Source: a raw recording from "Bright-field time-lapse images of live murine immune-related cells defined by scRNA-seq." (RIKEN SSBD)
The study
The depositors filmed single live mouse cells in bright field, then isolated each with an automated cell picker and profiled it by single-cell RNA sequencing, which gave its type. One set covers three cell lines (T cell, leukemia, hematopoietic progenitor), apparently imaged as a mixture (inferred from the file name); another covers primary blood CD4+ T, CD8+ T and B cells.

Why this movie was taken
It is one of many recordings in a collection pairing label-free movies with sequencing-defined cell types, and was not chosen for a particular event. This cell was assigned to the leukemia line. No treatment, stimulus or control is recorded; medium, temperature and substrate are unknown. Nikon Ti2-E inverted microscope, 20x objective, one focal plane, greyscale. Brightness is optical contrast and depends on focus; there is no reporter. 30 frames, 1 min apart, 0 to 29 min. The field is a 32 x 32 µm crop, apparently re-centred on the cell in each frame (inferred), so travel cannot be read from position. Frames of 100 x 100 px were enlarged 4x (0.08 µm per pixel as shown), so fine detail is limited; contrast is fixed, with no frames dropped or averaged.

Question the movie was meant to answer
What do the outline, size and internal bright-field texture of this cell look like over 29 min, and do they change?

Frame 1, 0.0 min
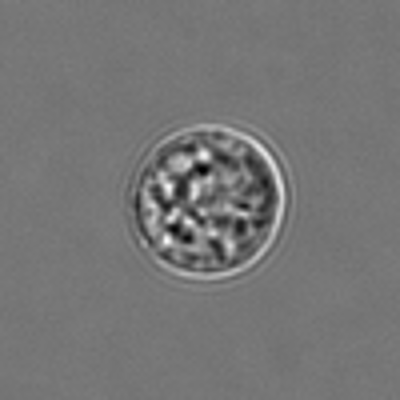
This is a single mouse leukemia cell, a blood-lineage cell that keeps dividing and, in other work, usually grows in suspension without needing firm attachment. Cortical actin and myosin under its plasma membrane hold it in tension against internal pressure, which favours a sphere unless the cell polarises, crawls, blebs or divides. Inside, a nucleus that is typically large in such cells shares the space with mitochondria, vesicles and other organelles, which motors and active cytoplasmic stirring keep rearranging in an active cell. The recording asks how stable this outline, size and internal organisation are over 29 min with no recorded stimulus, in a cell later typed by its RNA.

At the start the cell is rounded and unpolarised: it is about 12 µm across, with a smooth, continuous margin and no lamellipodium, uropod, large bleb or cleavage furrow. The unbroken edge gives no sign of lysis, but a single frame cannot show whether the cell is metabolically active. Its contents are uneven, with coarse, high-contrast structures concentrated on one side, probably clustered organelles or vesicles, and a finer-textured region toward the other that may overlie the nucleus. Without a label, and with contrast depending on focus, neither identity is certain, and rounding alone does not indicate mitosis.

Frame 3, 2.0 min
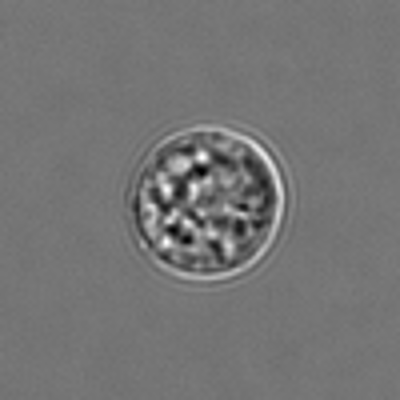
The cell holds both its spherical shape and its internal layout over these two minutes. Its diameter stays at 11.9 µm, with no bleb, protrusion or furrow. Balanced cortical tension and internal pressure would keep it so, but so would an inactive cortex.

The more informative result is inside: the coarse structures on one side, including the strongest-contrast ones, keep nearly the same shapes and relative positions at each minute, and the finer-textured region stays where it was. The cell has therefore neither rolled nor rearranged its larger organelles noticeably. This is unusual for the collection. Other leukemia-line cells recorded at the same interval crawl, bleb or extend protrusions, and even a progenitor cell that stays round changes its internal pattern almost completely from one minute to the next, although rolling may contribute. The stirring expected of an active cell is not visible here. In other lymphoid cells, removing ATP reduces vesicle motion (PMC7514293), so low energy, cold or loss of viability could explain the stillness, as could unusually tight caging of organelles by crowding and the cytoskeleton. Smaller movements would escape this resolution, and the intact margin gives no sign of lysis.

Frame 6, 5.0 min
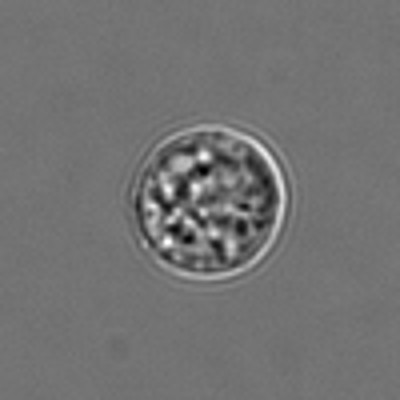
The cell stays in the same quiet state over these three minutes, with no change in size or shape and almost none in internal layout. The strongest-contrast organelles keep their positions to within about 0.1 µm, and the finer-textured region stays put, so the cell has not rolled. One elongated structure, lying between the densest body and the cell centre, is slowly becoming shorter and rounder, as its inner end loses contrast from minute to minute. An organelle tilting or contracting slightly would look like this.

At diffusion rates plausible for cytoplasm, a free vesicle of about half a micrometre would probably wander a micrometre or so in this time even without motors, so the larger structures are probably held by crowding, the cytoskeleton or neighbouring organelles. In other cells, ATP depletion also reduces organelle motion, so low metabolism or loss of viability would fit as well.

A small speck at the margin beside the coarse organelles neither grows nor retracts, unlike an active bleb, whose retraction alone typically takes 1 to 2 min (PMC4632591). The steady diameter gives no sign of osmotic swelling or apoptotic shrinkage.

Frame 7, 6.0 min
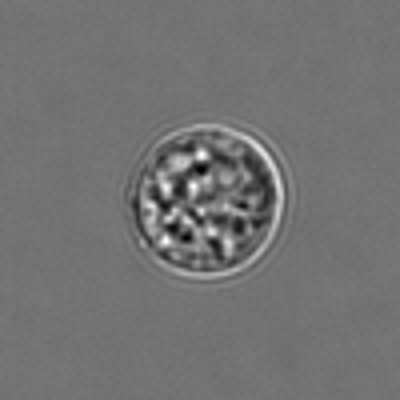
The cell remains in the same quiet, rounded state, with no change in diameter or outline. Its coarse organelles keep their spacing, and the speck at the margin stays beside the same organelles without growing or retracting. There is still no sign of polarisation, blebbing or entry into division.

One of the coarse structures has altered. A short, strong-contrast bar among them has thinned and lost about a third of its contrast since 4 min, in two successive steps, while its neighbours are steady. An organelle tilting or shifting slightly along the optical axis would do this without moving sideways, so confinement of the larger structures still holds for six minutes.

Within the finer-textured region, a small rounded patch stands out slightly more than it did a minute ago but has not moved relative to its neighbours. If this region overlies the nucleus, the patch could be a nucleolus, though a vesicle above or below it would look similar. A slight focus shift could produce the difference, so it is not evidence that the cell has reorganised. The general stillness would fit a tightly caged cytoplasm but more readily one with little active stirring.

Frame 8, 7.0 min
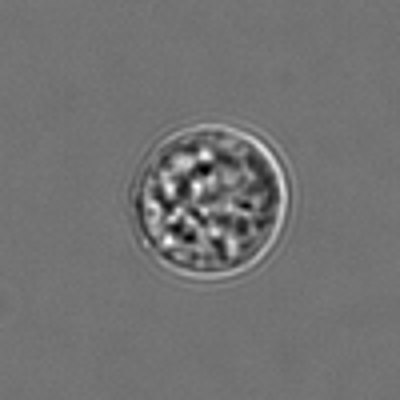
The cell shows no real change over this minute: it keeps its diameter and smooth outline, and its coarse organelles hold the same shapes and spacing. The whole pattern has shifted together by roughly a third of a micrometre, which re-centring of the crop could produce, so it shows neither crawling nor internal flow. The lack of rotation or distortion again suggests that the organelles are held in a common meshwork or packed against one another, now for seven minutes.

The rounded patch in the finer-textured region, which stood out a minute ago, is fainter again but in the same place. That reversal fits a small focus change better than a nucleolus or vesicle altering its structure, and leaves its identity open. The speck also stays fixed at the margin, so it is more likely a stable surface particle or small protrusion than a cycling bleb.

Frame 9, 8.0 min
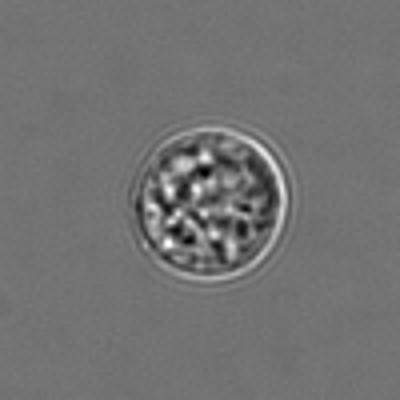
The cell stays rounded and mechanically quiet through this minute, with its diameter still about 12 µm and no bleb, protrusion or furrow. Its margin and coarse organelles shift together by about 0.2 µm, in keeping with re-centring of the crop, while their mutual spacing holds. The cell has neither rolled nor stirred its larger contents.

Among the coarse organelles, the bar that thinned between 4 and 6 min now reads as a thin, elongated structure, continuous over about 2 µm. Its neighbours keep their contrast, so a focus change alone is a poor explanation. A mitochondrion tilting slowly until more of its length lies in the focal plane would fit, as would two adjacent structures drifting into line. It has not moved sideways, so this is a change of tilt or depth within a cage rather than transport. The speck at the margin is slightly fainter but in place. The constant size and intact edge argue against lysis or marked volume change, while the small scale of the change implies little active stirring.

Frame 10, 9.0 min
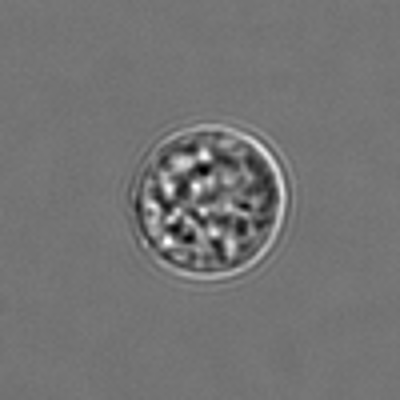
The cell stays in its quiet, rounded state, with no change in diameter or outline over this minute. Its margin and coarse organelles shift together by about 0.2 µm while keeping their spacing, so re-centring of the crop explains the shift better than crawling or internal flow. Confinement of the larger organelles now holds for nine minutes, with displacements of no more than about 0.1 µm. One-minute sampling limits this conclusion: organelles could jiggle quickly and return within their cages between frames, so what the movie rules out is sustained transport of these structures, not all motion.

The thin, elongated structure keeps the same course among its neighbours. A mitochondrion held in place would fit, but so would the edges of adjacent vesicles. A round spot near the cell centre has been gaining contrast little by little since the start, so slow change continues beneath the apparent stillness. The speck remains fixed at the margin. An intact, constant-size cell shows no sign of lysis or division, and the absence of transport favours low internal activity without proving it.

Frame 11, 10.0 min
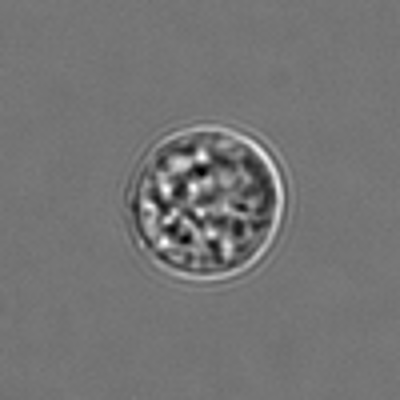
The cell changes little over this minute: it stays round at 11.9 µm, its coarse organelles keep their mutual spacing, and the speck stays fixed at the margin. Everything shifts together by about 0.25 µm, again in keeping with re-centring of the crop.

Set against the start, however, the interior is not frozen. The round spot near the centre now has roughly 1.7 times its initial contrast, and the elongated structure between the densest body and the centre has become a compact, round spot. These changes accumulated in small steps without sideways movement, so organelles are probably tilting or shifting slowly in depth, or the cell is tilting very slightly as a whole. Slow focal drift could contribute.

The diameter has varied by no more than about 0.03 µm in ten minutes, which limits net volume change to about 1%. That excludes osmotic swelling or apoptotic shrinkage so far, but not growth: a cell doubling in roughly 12 to 20 h, typical of such lines in culture, would gain no more than about 1% in this time.

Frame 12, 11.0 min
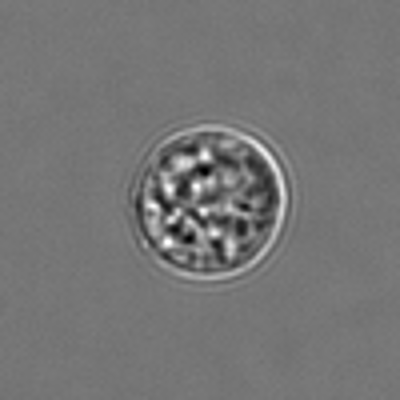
The cell stays rounded and quiet, with its diameter, outline and organelle spacing unchanged. Everything moves together by about 0.3 µm, again explained by re-centring. The dense spot on the margin, crisper a minute ago, has softened without moving relative to its neighbours, which fits focus better than bleb growth and collapse.

The lack of rotation also says something about how the cell sits. A 12 µm sphere floating freely in watery medium would be expected to turn by roughly 20° in a minute from thermal motion alone, and by several tens of degrees over eleven minutes, yet the organelle pattern keeps its orientation to within a few degrees. The cell is therefore probably held by weak adhesion or contact with the floor of the well, without spreading on it. A viscous medium could have the same effect. This restraint concerns the whole cell and is separate from the confinement of organelles inside it.

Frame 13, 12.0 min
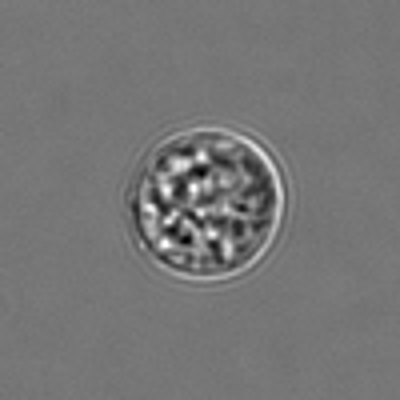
The cell does not visibly change over this minute. It stays rounded at about 12 µm, with no bleb, protrusion or furrow, and its coarse organelles keep their spacing and orientation while everything shifts together by about 0.3 µm, in keeping with re-centring. In twelve minutes no large organelle has moved sideways by more than about 0.1 µm, although several have slowly changed contrast or shape. That fits organelles confined inside a cell that is itself lightly held in place.

The margin beside the coarse organelles remains less crisply outlined than the opposite side, and a dense segment there sits slightly outside the main rim. This could be a shallow, stable bulge of the membrane or cortex, but uneven illumination or a tilted focal plane could also produce it. It has not grown or retracted since the last frame, so it shows no active blebbing or start of polarisation. The speck also stays fixed nearby.

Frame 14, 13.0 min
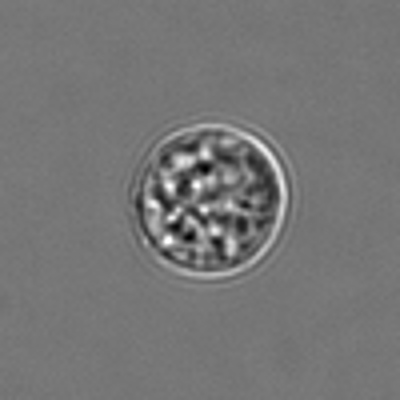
The cell does not visibly change over this minute. It stays rounded at about 12 µm, and its coarse organelles keep their spacing and orientation, which extends the evidence for confinement to thirteen minutes. Cell and contents move together by about 0.4 µm, roughly one original pixel along each axis, as a whole-pixel re-centring of the crop would produce. The dense segment and the speck at the margin move with the rest, so neither behaves like a cycling bleb.

The layout also bears on whether the roundness could be mitotic. In other mammalian cells, the metaphase spindle usually clears larger organelles from the cell centre and carries a band of chromosomes. Here, coarse structures reach into the middle from one side, and no such band is visible, so an interphase cell held round by its cortex is more likely. A plate seen face-on or out of focus could be missed, and earlier mitotic stages are harder to exclude.

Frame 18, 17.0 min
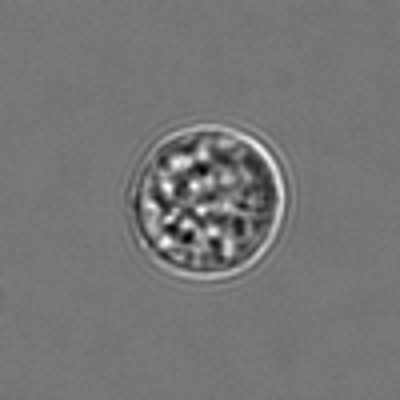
The cell stays mechanically quiet over these four minutes, but its interior shows one abrupt local change, unlike the slow drift elsewhere. The thin, elongated structure among the coarse organelles keeps its course through 16 min. By 17 min its end nearest the cell centre appears as a compact, strong-contrast spot 0.6 to 0.9 µm across, and the rest is less distinct. No other place inside the cell changes by even half as much from one minute to the next, and the immediate neighbours keep their shapes and spacing, so a focus shift is an unlikely explanation. One organelle has probably moved or changed shape inside an otherwise confined array.

A vesicle could have moved up or down into focus over that end, by a motor-driven step or by thermal escape from its cage. A mitochondrion tilting or rounding locally would look similar. The spot lies within about 0.3 µm of the bar seen in the first four minutes, so the same organelle may have tipped back. With only one frame after the change, neither its persistence nor its cause is settled, and it does not prove active metabolism. The steady 12 µm diameter and fixed orientation still give no sign of volume change, polarisation or division.

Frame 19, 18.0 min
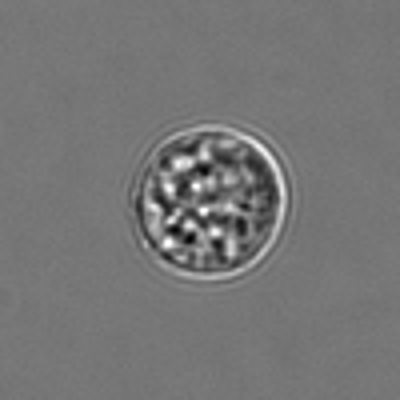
The compact spot that appeared in place of the inner end of the thin organelle is still there a minute later, in the same position relative to its neighbours. This makes single-frame flicker less likely and fits a small local rearrangement that has settled into a new stable arrangement. A vesicle that stepped into focus and was caged again would look like this, as would a mitochondrion that tilted or locally rounded. The spot is slightly crisper, but so are several other organelles, so focus rather than further change probably accounts for that.

The rest of the cell has not visibly changed. It stays round at about 12 µm, with the speck fixed at the margin, and cell and contents shift together by about 0.2 µm, in keeping with re-centring. One brief change followed by stillness fits rare motion within a mostly confined cytoplasm. Thermal escape could produce it without ATP, so it does not settle how metabolically active the cell is.

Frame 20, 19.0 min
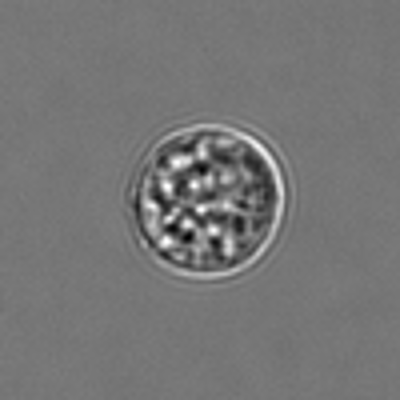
The local rearrangement seen at 17 min has held: the compact spot keeps its place among its neighbours for a third consecutive frame, to within a tenth of a micrometre, so whatever moved or changed shape is again confined for at least two minutes. The remains of the thin structure that led away from the spot are fading, and the spot now stands increasingly separate. A vesicle, or a mitochondrion that has rounded up, would look like this; a mitochondrion still extended in the focal plane fits less well.

A slower change is under way elsewhere. The densest body, beside the finer-textured region, is losing contrast, and the rounded structure between it and the margin is lengthening outward toward the margin. Neither moves sideways as a whole, so slow tilting or movement in depth is more likely than transport. The rest of the cell is steady: it stays round at about 12 µm, with its orientation and the speck at the margin fixed, while everything shifts together by about 0.2 µm, in keeping with re-centring.

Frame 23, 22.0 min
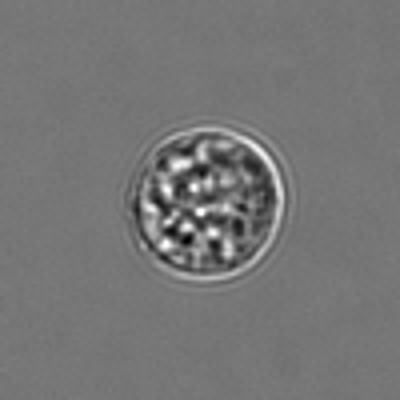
The cell stays quiet, and the rearrangement seen at 17 min has now lasted five minutes, so the organelle involved has settled into a new, stable position or shape. The compact spot keeps its spacing from its neighbours in every frame, with no change in roundness beyond flicker. The thin structure that once ran from it has almost gone, leaving it isolated. A rounded vesicle or a fragmented or locally rounded mitochondrion would fit better than a mitochondrion still extended in the focal plane.

The single abrupt event is not the only change in 22 min. The densest body is weaker, the structure beyond it has lengthened toward the margin, and several round spots are stronger than at the start. The interior pattern now resembles its first state with a correlation of about 0.85, against 0.99 between successive minutes, so it drifts steadily and in one direction. No large organelle has moved sideways by more than about 0.2 µm, which still suggests little long-range transport. The cell stays round at about 12 µm, without rotation, blebbing or a furrow. Its shift of about 0.2 µm with all its contents fits re-centring.

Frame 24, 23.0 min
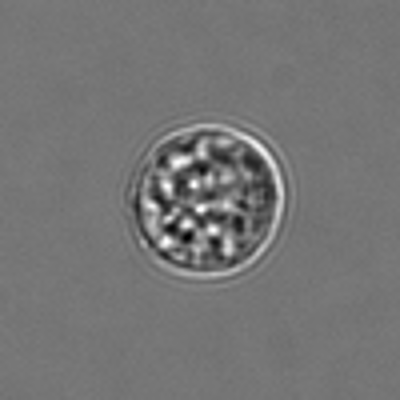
The cell does not visibly change over this minute. It stays round at about 12 µm, without a bleb, protrusion or furrow, and its coarse organelles keep their spacing and orientation while everything shifts together by about 0.2 µm, in keeping with re-centring. The speck and the dense segment at the margin move with the rest.

The compact spot from the 17 min rearrangement holds its place and shape for a sixth minute after it appeared, so there is no sign of renewed transport. A single displacement followed by trapping, or a lasting local shape change, fits. A motor could have delivered the organelle in one step and a tether held it afterwards, or thermal motion alone could have done so, so the event does not show that the cell was spending energy. The slow changes around the densest body continue in the same direction but are too small to see within one minute.

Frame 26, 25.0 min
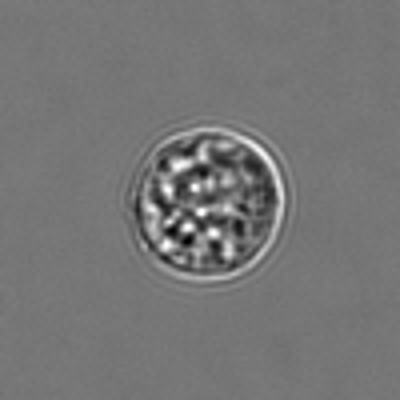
The cell does not visibly change over these two minutes. It stays round at about 12 µm with an intact margin, and its coarse organelles keep their spacing and orientation. The whole pattern holds at 24 min, then shifts together by about 0.3 µm at 25 min, as re-centring would produce, so there is no sign of crawling, internal flow or rolling.

The compact spot from the 17 min rearrangement has now held its place and shape for eight minutes, with its centre steady to within a tenth of a micrometre. The last trace of the thin structure that led away from it has disappeared. Whatever triggered the change, no sustained transport followed. Together with the missing protrusions and stirring, this points toward low internal activity, although nothing here measures metabolism directly.

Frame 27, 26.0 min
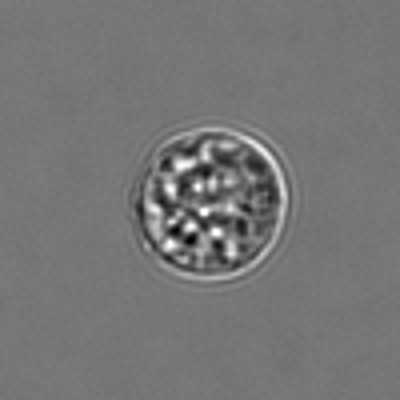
The cell does not visibly change over this minute. It stays round at about 12 µm with an intact margin, and its contents keep their spacing and orientation while everything shifts together by about 0.2 µm, in keeping with re-centring. The compact spot from the 17 min rearrangement holds its place for a ninth minute. The dense segment at the margin does not extend further out, so it gives no sign of a growing bleb.

The interior has so far changed in two ways. One organelle altered abruptly within a minute, and several others slowly gained, lost or reshaped their contrast over many minutes while staying almost in place. One abrupt event is too few to give a rate. The slow changes could be organelles tilting or shifting in depth, a tilt of the whole cell by a degree or two, or some focal drift. None involves transport over a micrometre, so confinement of the larger organelles stands, but neither kind of change shows whether active forces drive it.

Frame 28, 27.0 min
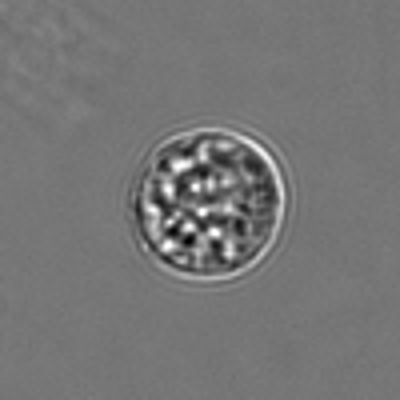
The cell stays quiet and shows no visible response to a new feature in its surroundings. A faint, mottled, fringed patch appears in the medium several micrometres from the margin. The cell's own contents keep their contrast, so a focus change is unlikely, and the patch is probably the blurred edge of another cell or particle drifting above or near the focal plane. Its identity is uncertain, and it does not visibly touch the cell.

The margin facing the patch sends out no protrusion or bleb, and the cell stays round at about 12 µm. The organelles keep their spacing and orientation, including the compact spot from the 17 min rearrangement, now in place for ten minutes, while everything shifts together by about 0.2 µm, in keeping with re-centring. If something did drift past, any flow around it was too weak to roll the cell noticeably, which fits light attachment to the substrate. One minute is too short to exclude a slower response.

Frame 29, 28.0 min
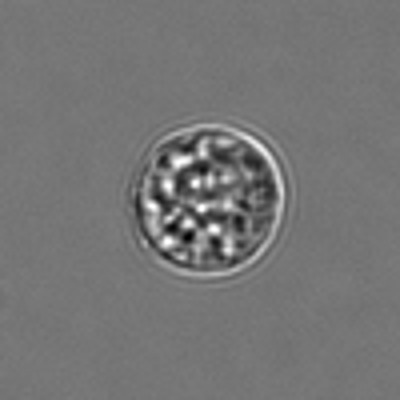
The cell stays quiet now that the feature in its surroundings has gone, and shows no delayed response in the minute after it appeared. The mottled patch was there in only one frame, which fits debris or another cell passing out of focus better than a neighbour settling nearby. It covered about 10 µm of the field and left within a minute, faster than thermal motion would readily carry a cell-sized object, so either a gentle current carried it or a motile neighbour moved by. Other cells in this collection change shape and extend protrusions actively, so the second is possible. Because the crop follows the cell, only their relative motion is known, but the cell moving away instead would need a rapid glide without any polarisation or rolling.

The cell keeps its 12 µm round outline, and its organelles hold their spacing and orientation, including the compact spot, now in place for eleven minutes. Everything shifts together by about 0.3 µm, in keeping with re-centring. The lack of rolling again fits a lightly held cell, but any current near it may simply have been too weak to turn it.

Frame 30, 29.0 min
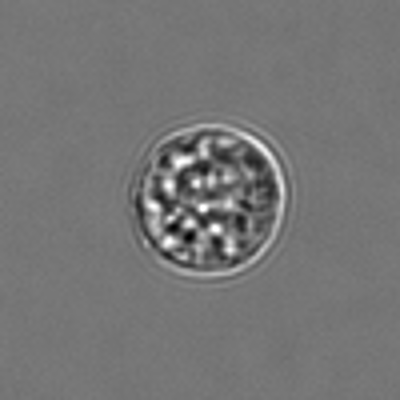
The cell ends the recording in the same quiet, rounded state, with no visible change over this last minute. It remains 11.9 µm across with an intact margin, and the compact spot from the 17 min rearrangement has held its place for twelve minutes. The drifting patch has not returned, and the margin that faced it still shows no bleb or protrusion, so there is no response two minutes later.

Over 29 min, outline and size stay constant. A cell doubling in 12 to 20 h would have widened by roughly 0.07 to 0.11 µm, and no such increase appears. The internal texture changes in two ways: one abrupt, lasting local event, and a slow drift in contrast or shape of more than half of its resolved structures, none of which moved sideways by more than about 0.2 µm. The larger organelles are therefore held by crowding or the cytoskeleton, and the whole cell is probably lightly held in place.

Nothing indicates division, polarisation, lysis or volume change. Other cells in the collection, including one that stays round, remodel their interiors every minute, so a cooled, energy-depleted or non-viable cell is more likely here than an ordinary active interphase cell. A usable RNA profile suggests that it was not long dead, but without a viability or ATP reporter the movie cannot decide.

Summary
This mouse leukemia cell stayed rounded and unpolarised from 0 to 29 min, 11.9 µm across, with no bleb, protrusion or furrow. Its larger organelles kept their positions to within about 0.2 µm and its orientation held to about a degree, which suggests that crowding or a cytoskeletal meshwork confined them and that light contact kept the whole cell from rolling.

The interior was not frozen. Between 4 and 8 min a short bar became a thin, elongated structure. Between 16 and 17 min the inner end of that structure was abruptly replaced by a compact spot, which persisted to 29 min while the rest faded. More slowly, the densest body weakened from about 12 min onward, a structure beyond it lengthened toward the margin, and several round spots grew stronger. A mottled feature in the medium at 27 min was gone by 28 min, without a visible response.

Compared with other cells in the collection, this one is strikingly inactive. Three other leukemia-line cells and a T-line cell deform or protrude, and even a round progenitor changes its internal pattern every minute. Low energy, cold or loss of viability is therefore more likely than ordinary active interphase, but no reporter confirms it.

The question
The movie answers clearly for outline and size: the cell stays round and smooth-edged, and its diameter varies by less than 0.1 µm, so any net volume change was within about 2%. The widening of roughly 0.07 to 0.11 µm expected of a cell doubling in 12 to 20 h does not appear.

It answers only partly for internal texture. Successive minutes look almost identical (correlation about 0.99), but the pattern drifts steadily away from its first state, to about 0.79 at 29 min, with more than half of the resolved structures changing contrast. One focal plane and no label cannot show how much of this is organelles tilting or moving in depth, a slight tilt of the whole cell, or focal drift, or which organelles are involved.

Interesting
First, the cell lacks the stirring and protrusion seen in other cells. Confidence is high for the difference and moderate at best for the cause. In Jurkat T cells, ATP depletion reduces vesicle motion (PMC7514293), and reducing myosin II activity stabilises internal features (PMC8508806). A viability dye and an ATP reporter, at recorded temperature, would test this. That the cell could be typed by its RNA suggests it was not long dead.

Second, one organelle changed abruptly at 17 min and then stayed put. A vesicle may have stepped into a new cage, or a mitochondrion rounded locally. I am confident of the change but not of its cause. Rapid z-stacks with mitochondrial and lysosomal dyes, with and without motor inhibitors or ATP depletion, would test it.

Third, many structures drifted slowly in contrast while staying in place. The rim changed much less than the interior, which argues against focus as the whole explanation. Confidence is low to moderate that this is real remodelling. Quantitative phase imaging in three dimensions would separate it from tilt and focus.

Fourth, the cell kept its orientation for 29 min, although a free sphere of this size should rotate thermally. Weak adhesion or contact with the floor is likely, with moderate confidence. Imaging its contact with the floor by interference reflection, on adhesive and non-adhesive coatings and in media of known viscosity, would test this.

